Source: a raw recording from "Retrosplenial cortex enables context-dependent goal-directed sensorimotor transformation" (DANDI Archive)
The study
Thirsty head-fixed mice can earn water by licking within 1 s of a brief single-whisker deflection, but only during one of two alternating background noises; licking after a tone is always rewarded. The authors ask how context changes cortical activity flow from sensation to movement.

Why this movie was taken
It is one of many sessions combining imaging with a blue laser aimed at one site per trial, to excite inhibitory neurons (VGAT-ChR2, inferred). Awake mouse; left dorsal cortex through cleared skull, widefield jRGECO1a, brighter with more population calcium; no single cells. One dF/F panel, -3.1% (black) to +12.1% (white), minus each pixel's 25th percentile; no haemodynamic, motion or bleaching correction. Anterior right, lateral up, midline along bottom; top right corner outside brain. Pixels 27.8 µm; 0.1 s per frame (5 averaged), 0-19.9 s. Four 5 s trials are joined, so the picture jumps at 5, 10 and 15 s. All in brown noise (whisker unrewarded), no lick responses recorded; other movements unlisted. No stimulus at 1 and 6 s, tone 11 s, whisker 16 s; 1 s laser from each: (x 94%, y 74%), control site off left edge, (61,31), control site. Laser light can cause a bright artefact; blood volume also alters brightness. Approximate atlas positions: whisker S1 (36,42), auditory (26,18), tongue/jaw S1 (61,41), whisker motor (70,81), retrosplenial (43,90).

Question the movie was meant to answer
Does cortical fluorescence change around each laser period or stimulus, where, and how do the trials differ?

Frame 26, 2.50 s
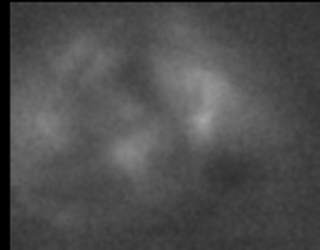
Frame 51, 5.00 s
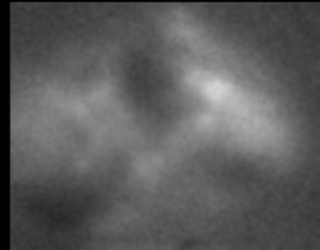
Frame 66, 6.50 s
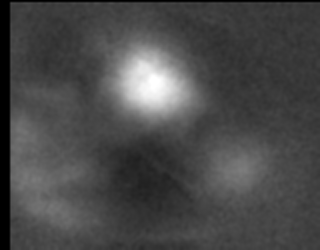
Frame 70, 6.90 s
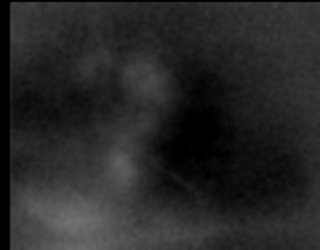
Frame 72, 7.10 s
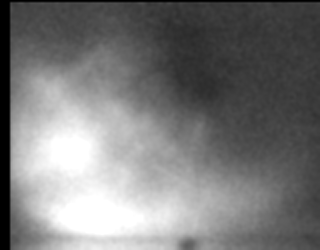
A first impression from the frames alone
The frontal partner appears to move with the S1 focus, as if one continuous sensory-motor map were being read out rather than one fixed pair. Seen in frames, positions judged by eye: the S1 focus is not always in the same place. When it is most posterior (5.1 s) the frontal spot is most posterior and medial. Intermediate S1 foci (0.5, 8.5, 18.1 s) go with an intermediate frontal spot. Anterior S1 foci (6.5 and especially 15.9 s) go with a frontal spot shifted forward and laterally. The tongue/jaw S1 with lateral frontal pairing (14.9, 18.7 s) could be the far end of the same gradient. Established: S1 projects topographically to motor cortex. Inference: the notes' two loops may be two ranges of one ordered map, visible in single spontaneous events within 20 s. Few events and broad widefield blur limit confidence.

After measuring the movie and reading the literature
Frontal activity spot shifts with the sensory spot
In one mouse, when a spontaneous burst lit up a more forward part of face-touch cortex, its partner spot in motor cortex usually lay further to the side and slightly further forward, as expected if the two areas share an ordered map.

Two tests needed for the larger claim do not support it. Whether one moving spot or a few fixed patches makes the frontal shift is a tie (held-out residual 0.087 against 0.093 for two patches; three patches, with more freedom, 0.058). Extension to the tongue/jaw pair could not be tested: only 3 of 22 separated bursts lie in that range. Cause cannot be tested without silencing the sensory site, faster timing or face video.

The observation itself holds. In a head-fixed mouse that is not licking, face somatosensory cortex lights up in brief bursts with a fainter partner in frontal motor cortex. In the named frames, as the sensory focus moves forward from about 107 to 168 pixels, the partner runs from (217,199) to (243,158). Across the whole clip, 23 of 29 bursts have their partner within 8 pixels of the place predicted from the other bursts; a fixed spot manages 14 and shuffles at most 16. The rank correlation is -0.94 with lateral position and +0.79 with forward position. It survives removing every laser period and correcting for tongue/jaw brightness and burst size. A fixed artificial spot in the same frames does not move, so blur and filtering are not the cause; averaging could imitate continuity but not the following.

Some measurements are weaker. One trial gave only -0.52, and one narrow range of sensory positions no relation. Between successive frames the sideways component follows, 10 of 11 larger steps, but the forward one not significantly.

The same mouse repeats it in two other sessions (-0.70, -0.67), where the main movie's line catches 13 of 16 and 13 of 22 events. In the second mouse correlations are weak (-0.31, -0.25); with a free offset the line catches 9 of 17 and 11 of 17, modestly above shuffles of 7 and 8. The calcium-insensitive control is at chance, 5 of 13, although its correlation was -0.29. Detection settings for these movies were chosen after fixed thresholds failed.

The best explanation is an ordered sensory-to-motor map. The nearest paper opened, PMC11469677, shows by optogenetic stimulation and tracing that moving the sensory site moves the frontal hotspot, with slopes of 0.46-0.66; here it is about 0.51 in size. What is left is that spontaneous bursts follow such a map event by event, along the front-back sensory axis. That the wiring, rather than a common ordered input, produces it is inference: the peak is at zero lag at 0.1 s. The source paper, by caption, plots fixed-seed maps; no passage found reports this. It is a clear effect in one mouse and a new case of a known kind.

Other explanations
1. Two or three fixed frontal patches mixed in varying proportion (an ordered but discrete map). Not excluded: held-out residual 0.093 (two patches), 0.087 (one moving spot, equal freedom), 0.058 (three patches, more freedom); in-sample NMF with three also beat the moving spot (0.082 against 0.104). For a moving spot: mid-track width about 18 px against about 25 px for a mixture of the ends; but real spots at other positions were also about 24 px, so the width test is not clean. About 40-50%.
2. Tongue/jaw activity or S1 blur dragging a fixed spot. Partial r -0.33 in the loosely selected set went against the finding; in the in-range set it is -0.90. Synthetic fixed spot does not move. About 5%.
3. Blood volume or movement. Foci move in different directions, so not a rigid shift; tdTomato 5 of 13, at chance, no diagonal. But one control movie, another mouse, and its rho was -0.29. No correction applied. About 5%.
4. Laser. Holds with all laser periods removed. About 1%.
5. Common ordered drive (thalamus, movement) rather than cortical relay: untested; compatible with the finding.

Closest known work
Nearest: PMC11469677 (opened at passages; eLife 2024, awake jRGECO1a widefield). Same: the frontal hotspot moves with the sensory site, slopes 0.46-0.66, tracing agrees, called reflected maps. Different: laser-evoked, sites moved mediolaterally at about 1.5 mm posterior and the hotspot moved front-back; here bursts are spontaneous, the S1 focus moves front-back and the frontal spot mainly sideways. That paper cites Mao 2011 (anatomy), Ferezou 2007 and Matyas 2010 (function) for whisker somatotopy carried into frontal cortex; these were not opened. Left as new: event-by-event following in spontaneous activity along that other axis, in one mouse clearly.
PMC5328594 (opened at passages): barrel-cortex spikes linked to barrel and motor mesoscale signals; no position regression in the passages found.
PMC4909937 (opened at passages): distinct motor islands for barrel and hindlimb seeds; fixed seeds.
Vanni and Murphy 2014, probably closest for spontaneous maps, could not be opened, nor could an id tried for Mohajerani 2013; they may already contain this.

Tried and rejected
Fixed thresholds in other movies: too few events, no relation or opposite sign; temporal high-pass and per-movie thresholds followed. Seed-map slope against circular shifts: p 0.045-0.08 in calcium, 0.015 in tdTomato, so not a valid test. Two-extreme-template mixture (residual 0.52): extremes contaminated by tongue/jaw events. Lag: zero at 0.1 s. S1 y added little (R2 0.85 to 0.87); its range was too small to test the published lateral-to-anterior rule. Tongue/jaw range: only 3 of 22 separated bursts had S1 x over 172, and there the two regions are often joined, so the extension is untested. Averaging and excerpt: 0.1 s averaging can blend a moving spot or two patches, so it could imitate continuity, but it cannot make a fixed spot follow S1. A per-pixel constant baseline cannot either, and removing slow change within trials left rho -0.89. Trial joins: shuffling within trials. Surface projection and blur limit the patch test. The excerpt is 20 s of one session.

